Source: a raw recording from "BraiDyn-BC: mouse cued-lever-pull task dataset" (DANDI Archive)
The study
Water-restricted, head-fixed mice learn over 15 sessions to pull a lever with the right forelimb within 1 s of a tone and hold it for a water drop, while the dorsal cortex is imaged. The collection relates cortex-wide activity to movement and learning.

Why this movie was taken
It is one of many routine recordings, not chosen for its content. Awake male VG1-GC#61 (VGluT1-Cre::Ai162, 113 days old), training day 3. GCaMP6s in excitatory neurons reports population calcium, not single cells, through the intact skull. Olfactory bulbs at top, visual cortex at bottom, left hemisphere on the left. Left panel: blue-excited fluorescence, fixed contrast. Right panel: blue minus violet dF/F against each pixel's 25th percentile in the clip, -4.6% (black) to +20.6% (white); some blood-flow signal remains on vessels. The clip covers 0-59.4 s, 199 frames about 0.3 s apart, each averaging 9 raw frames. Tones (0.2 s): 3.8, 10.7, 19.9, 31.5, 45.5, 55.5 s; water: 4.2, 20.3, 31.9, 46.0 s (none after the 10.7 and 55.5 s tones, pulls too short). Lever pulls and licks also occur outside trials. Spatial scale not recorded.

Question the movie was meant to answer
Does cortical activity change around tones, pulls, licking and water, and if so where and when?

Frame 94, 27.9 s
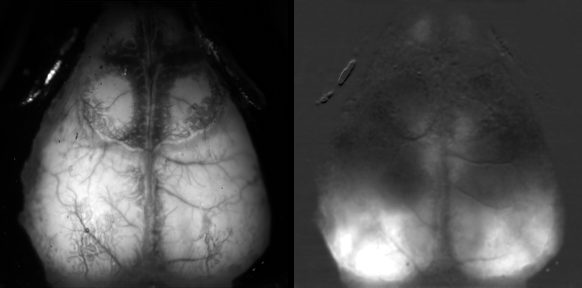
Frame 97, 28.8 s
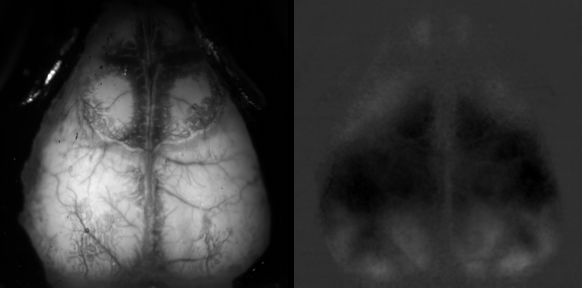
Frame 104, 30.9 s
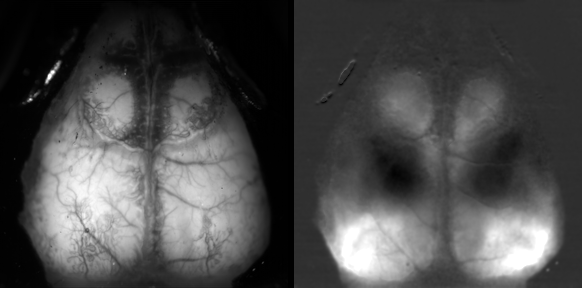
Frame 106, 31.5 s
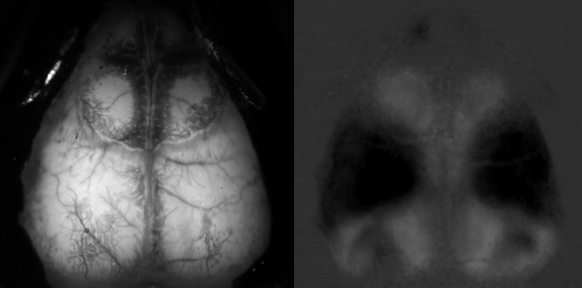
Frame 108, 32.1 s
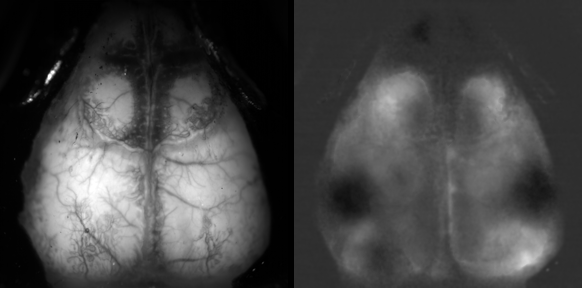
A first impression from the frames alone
Intense visual bursts give way to deep sensorimotor silence, and successful pulls follow two of them. Seen: visual calcium surges on both sides at 27.9, 30.9 and 44.7 s, to about 20% or display saturation. Limb and lateral cortex then falls far below baseline by 28.8-29.4, 31.5 and 45.3-45.6 s. No pull or lick is recorded at the peaks, and body load is low around the last two. Tones at 31.5 and 45.5 s fall in the silence, yet rewarded pulls start within about 0.3 s. Earlier checks found the bursts in uncorrected fluorescence, with image shifts far too small to make them. Inference: a brief synchronized or arousal-linked state, with loss of thalamic or neuromodulatory drive to sensorimotor cortex, from which the cortex recovers almost at once. Blood-flow subtraction deepens the 31.5 s trough.

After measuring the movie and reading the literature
Visual cortex bursts precede brief sensorimotor calcium dips
In one waiting mouse, both visual cortices flashed with activity three times for about half a second, and each time the touch-and-movement cortex dipped below its usual level within about a second and a half, yet the mouse still pulled the lever correctly when a tone came during two of the dips.

What cannot be tested comes first: no eye video, electrical recording or full-rate frames were available, so cause and mechanism are open. The simple test for a burst-driven fall also came out negative: sensorimotor level after bursts is not lower than before them (pooled p=0.60, n=17).

What is seen is clear. While this mouse waited between trials, visual cortex on both sides fired three large, short bursts, reaching 13-21% in blue fluorescence and nearly the same after correction. They are brief (0.5-0.7 s) and stand apart from the clip's other main visual peaks. Retrosplenial cortex joins in and frontal motor cortex is spared. After 3 of 3 bursts, limb and lateral sensorimotor calcium falls to the lowest values of the minute, -2.5 to -4.3% in blue. Limb cortex was already low before the second burst, whose dip is also deepened by blood-flow subtraction. Reduced population calcium is not silence.

Neither image motion (0.14-0.18 px, uniform), display limits, nine-frame averaging nor the percentile baseline can produce the sequence, though averaging hides the true burst width and the excerpt gives no rate.

Sharp bursts appear in 5 of 5 other movies. Deep dips follow 3 of 5 in the same mouse, a result that weakens at other thresholds, but only 1 of 9 in three other mice, which is chance. Compared with frames equally quiet beforehand, however, the minimum after bursts is lower in 13 of 15 matchable events in six movies and 10 of 12 outside the main clip. Thus a small burst-associated undershoot is supported, a deep one only in mouse #61, and causation not at all. Many low frames elsewhere have no burst before them.

The behavioural claim is mostly task design. Every pull restarts a 3-4 s wait, so tones land in quiet spells. Two tones cannot test success; pull lags match the clip's other hits, and hits in other mice also start from low sensorimotor activity.

I favour a synchronized quiet-wake event. Interictal-like activity is a serious rival: some GCaMP6 lines show it, mainly in anterior cortex, and induced V1 interictal events have a similar duration followed by quiet, although the source paper states that such activity was absent. A blink, eye movement or stray light could also drive both visual cortices. The source passages I read do not report the sequence. Related rise-then-fall patterns exist around arousal and hippocampal ripples, and V1-retrosplenial oscillation is known. What remains new is narrow: the undrugged posterior burst with sensorimotor dip in a waiting mouse.

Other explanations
1. Interictal-like event of GCaMP transgenic mice (about 20%). For: in the main clip a distinct cluster of large, brief, bilateral events above 10% dF/F, followed by reduced activity; picrotoxin-induced V1 interictal events last a median 0.5 s and are followed by LFP quiescence. Against: the source paper says its animals showed none; transgenic events favour antero-lateral cortex and are weak or absent in visual cortex; in other clips sharp and slow peaks overlap in width. Untested: true width (0.3 s frames) and LFP.
2. Visual drive from a blink, saccade, eye opening or stray light (about 15%). For: bilateral filling of visual areas, abrupt onset, a burst-linked image shift that could reflect a twitch; cross-modal suppression could follow (my inference). Against: no light event recorded; the shift may equally be a motion-correction bias. Untested: right-eye video.
3. Unrecorded facial or postural movement or an arousal transient (about 12%). For: the source paper reports V1 following pupil dilation; PMC5883328 reports V1 depolarization then hyperpolarization. Against: frontal and limb cortex do not rise with these bursts as with pulls; published effects are tied to locomotion. Untested: pupil and face video.
4. Motion, blood-flow, averaging or display artefact: under 3% for the bursts and existence of the dips. Corrected depth and sharpness of the 31.5 s dip are partly processing effects.

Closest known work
Nearest: PMC5550430 (opened): picrotoxin-induced interictal events in V1, median 0.5 s, followed by relative LFP quiescence. Same: brief V1 burst then quiet. Differs: drug-induced focus; sensorimotor dips not in the passages read. Left as new: an undrugged, bilateral event in a task-waiting mouse with dips in limb and lateral cortex and sparing of frontal cortex.
PMC5604087 (opened): brief, bilateral, >10% dF/F events in some GCaMP6 lines. Differs: antero-lateral focus; Ai162 not listed in the passages read.
PMC12894671 (opened): spontaneous 5-Hz bouts in V1; retrosplenial co-oscillation detailed for evoked bouts. Differs: oscillation, not resolvable at 3.3 Hz; no sensorimotor dip in the passages read.
PMC5883328 (opened): locomotion/arousal depolarizes then hyperpolarizes V1 and hyperpolarizes barrel cortex. Differs: movement-linked, mice running.
PMC9876570 (opened): awake ripples, neocortical rise then deactivation, strongest in retrosplenial cortex. Differs: hippocampus-triggered, voltage signal, sub-second.
PMC8152899 (search abstract only): LGN activity tracks arousal; a lead for mechanism.

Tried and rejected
Saturation: rejected with blue intensity rebuilt from the left panel. Blood-flow subtraction as sole source: rejected; it deepens the 31.5 s dip. Motion: 0.14-0.18 px, uniform; a check saw only the bright reflection move, which a check showed to be a whole-image shift. 'Already quiet' as the whole explanation: my first draft favoured it from the null post-minus-pre test; the level-matched control argues against it, so the two tests disagree and I report both. Deep dips as a general feature: rejected, 1 of 9 in other mice. Special pull success after bursts: not testable (2 tones); mouse #52, with the most events (7), missed 8 of 9 tones, but performed poorly all session.
Averaging and excerpting: each frame averages 9 raw frames, which can widen and lower a burst but not create one over 2-3 frames; percentages depend on the clip's 25th percentile, but the dips are the clip's lowest frames whatever the baseline. One minute of a 30 min session gives no rate.

